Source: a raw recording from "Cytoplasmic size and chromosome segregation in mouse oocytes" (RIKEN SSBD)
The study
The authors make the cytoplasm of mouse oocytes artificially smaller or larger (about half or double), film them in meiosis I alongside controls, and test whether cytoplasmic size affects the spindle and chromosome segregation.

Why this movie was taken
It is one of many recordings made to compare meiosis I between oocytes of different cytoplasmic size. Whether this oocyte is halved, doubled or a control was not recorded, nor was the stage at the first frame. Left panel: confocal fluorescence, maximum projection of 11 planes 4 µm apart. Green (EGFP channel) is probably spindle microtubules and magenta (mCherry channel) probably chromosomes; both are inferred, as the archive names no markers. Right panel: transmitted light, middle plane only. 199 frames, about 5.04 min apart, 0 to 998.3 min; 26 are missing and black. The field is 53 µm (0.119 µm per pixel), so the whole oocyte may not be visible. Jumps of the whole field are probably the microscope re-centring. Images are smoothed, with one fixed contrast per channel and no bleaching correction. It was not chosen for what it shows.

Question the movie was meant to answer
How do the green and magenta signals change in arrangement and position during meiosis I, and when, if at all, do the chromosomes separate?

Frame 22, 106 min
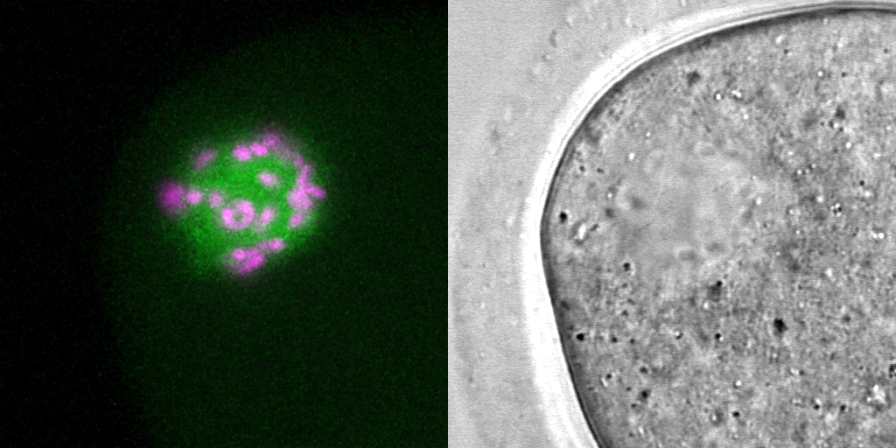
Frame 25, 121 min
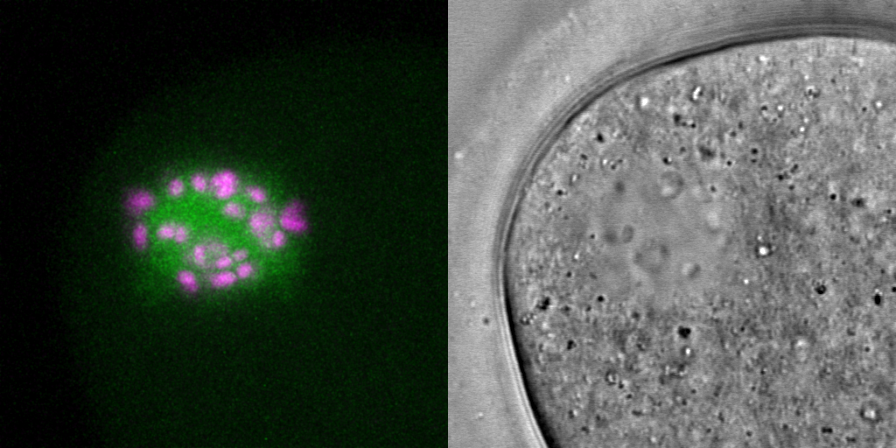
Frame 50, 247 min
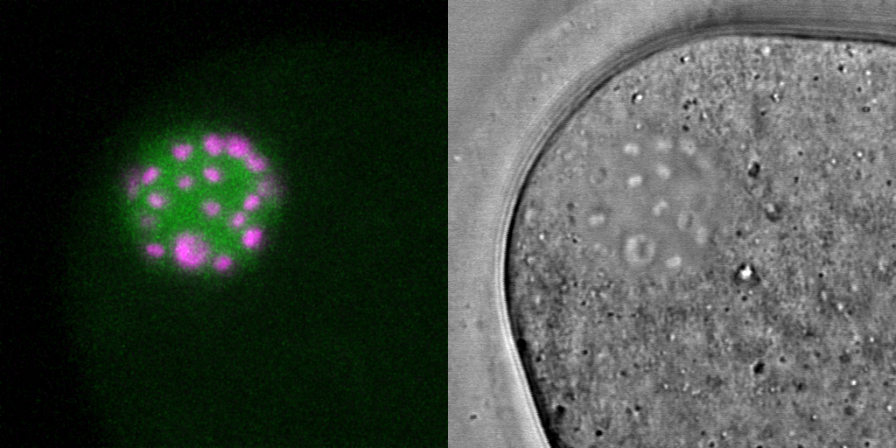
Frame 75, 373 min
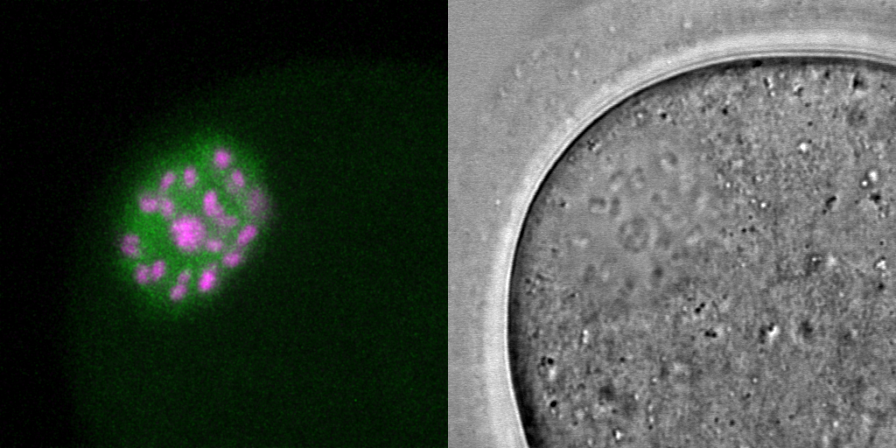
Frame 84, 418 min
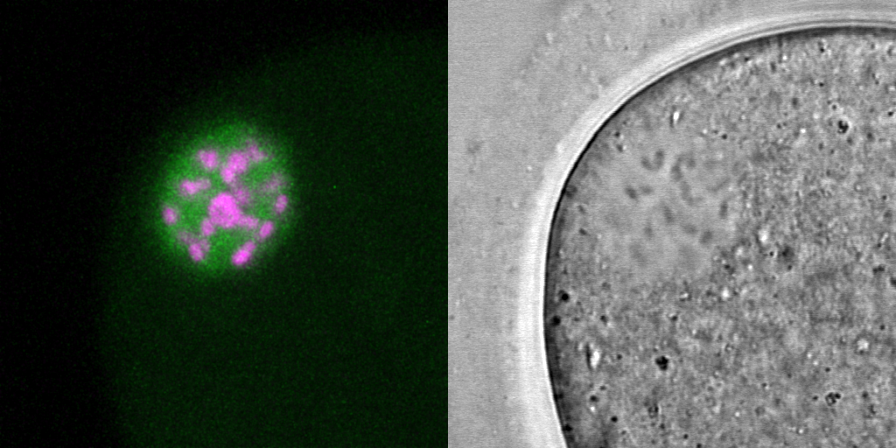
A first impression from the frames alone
A long-lived 4 µm chromatin ring that may descend from perinucleolar chromatin. Seen: a ring about 4 µm wide persists for hours in chromatin signal and in transmitted light, where it appears to enclose some material at 247-373 min. A matching bright central body is present until just before anaphase. At 0 min chromatin coats two nucleoli, and at 25 min a ring of similar size lies at one end of the condensing chromatin, although continuity between 25 and 86 min is not traced. Inference: several bivalents, perhaps nucleolar-organiser chromosomes, may stay tied around a nucleolar remnant. The plainer alternative is one ring bivalent with two crossovers. A linked cluster would need to be resolved quickly at anaphase, since no obvious laggard follows.

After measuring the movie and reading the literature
Several chromosome pairs may travel as one
In one of four filmed mouse egg cells, a round, at times ring-shaped chromatin body about 4 micrometres wide, with several times the signal of an ordinary chromosome pair, was followed for almost five hours of the first meiotic division, and a similar bright body was still there just before the chromosomes separated.

What cannot be tested comes first: the deposited movie is a maximum projection of planes 4 µm apart, without kinetochore or nucleolar markers, so neither the exact number of bivalents nor what joins them can be settled. The claim concerns 1 of 4 oocytes, of unknown treatment.

When a mouse oocyte resumes meiosis, its 20 chromosome pairs (bivalents) normally become separate bodies on a ball of microtubules. Here one body differs. From frame 18 it is a ring about 4 µm across, visible in chromatin fluorescence and also in single-plane transmitted light, so projection did not create it. It was found in 31 of 39 readable frames between 34 and 77, and inspection filled most gaps.

It probably contains several bivalents. Its signal is 4.7 times that of the median compact single and 20% of the total. By eye 16 other bodies are seen at frames 70 and 73, but up to 18 at frame 43, which leaves between two and four. The comparison has weaknesses: singles were limited by size, one frame gives only 2.4 times, and projection dims out-of-focus singles and may inflate the ratio. A single ring bivalent is unlikely but not excluded. Transmitted light shows spots inside the circle, as expected for grouped chromosomes.

Whether it is a hollow ball is open. It appears as an open ring in some frames, but most radial profiles have no central dip, and it is barred at frames 14-15 and lobed at 35-36.

A bright body of similar size lies near the spindle middle until frame 119, is absent at frame 120, and two sets are apart at 121. Crowding makes identity after frame 77 an inference. The sets differ in signal by 0-13%, too coarse to exclude an error, though no obvious laggard is seen.

Nucleolar descent is not supported. The small ring at frame 6 cannot be followed through the clump at frames 7-13; in movie L39 a similar early ring leaves no lasting body. The green deficit is almost absent in the open-ring frames 41-48 and appears later.

None of three other movies shows a persistent ring-shaped body by inspection, but they contain overlaps and clumps on which the detector also fires, in 12/32, 21/50 and 13/40 frames.

The nearest paper opened, PMC4016838, describes perinucleolar chromatin forming 4-5 groups that separate before the rosette. What remains new is one group lasting hours longer. The source paper could not be read beyond its abstract. Original z-stacks and a kinetochore marker would decide.

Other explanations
Alternatives to a cluster:
1. One ring bivalent with two crossovers, about 10%. For: open ring; bar at frames 14-15 could be the ring edge-on; 18 other bodies at frame 43 comes close to 19. Against: 4.7 times the median signal, when the largest mouse chromosome is about 1.5 times the mean (established knowledge); 16 other bodies at frames 70 and 73.
2. Overlap in projection, about 7%. For: clumps and high ratios occur in other movies. Against: hours of persistence; outline in single-plane transmitted light.
3. Translocation multivalent such as a ring of four, about 4%; it holds two bivalents' mass, compatible with 18 others but not with 4.7 times. Remaining about 4% for other causes.
Sub-cases of a cluster, on what joins it:
4. Nucleolar remnant at the centre, about 20% overall. For: perinucleolar rings at frames 1-6; green deficit after frame 50. Against: ring not traceable through the clump at frames 7-13; elongated bar at 14-15; almost no green deficit in the open-ring frames 41-48; no central dip in most frames; spots inside; L39 shows a similar early ring leaving no lasting body.
5. Vesicle or inclusion coated by bivalents, about 8%; same objections, no marker.

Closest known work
Nearest, opened in passages: PMC4016838, time-lapse of mouse oocyte chromatin; the perinucleolar ring condenses at GVBD and 4-5 large chromocentres form, then become smaller and more numerous as chromosomes drift apart before the rosette. Same: grouping of chromosomes after the nucleolus goes. Left as new: one round multi-bivalent body still present hours later in prometaphase, in 1 of 4 oocytes.
PMC11503394 (passages): review; the karyosphere disintegrates gradually at GVBD and stays recognisable for some time; no persisting body on the metaphase spindle in the passages read.
PMC9194678 (passages): PML/SUMO around MI chromosomes; no chromatin ball in passages.
PMC8082495 (passages): oocyte fibrillarin; nothing on remnants tied to bivalents in passages.
PMC4507009 (opening only): MI chromosome tracking; errors from univalents, not clusters.
Abstracts only: PMC2562520, Drosophila male condensin II mutants with heterologous associations; PMC2615114 and PMC4207608, heterochromatic threads in Drosophila oocytes.

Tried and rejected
Nucleolar continuity from frame 6: not traceable through the clump at frames 7-13, with 8 and 12 missing. Detector as a discriminator: failed, fires in 12/32, 21/50 and 13/40 control frames. Hollow sphere: not established, as most radial profiles lack a central dip and the body is barred or lobed at frames 14-15 and 35-36. Green exclusion as proof of a core: rejected, nearly absent in frames 41-48. Balanced segregation: not shown, set ratios of 1.00-1.13 cannot exclude a one-chromosome error. An exact meiosis II count was impossible because of overlap.

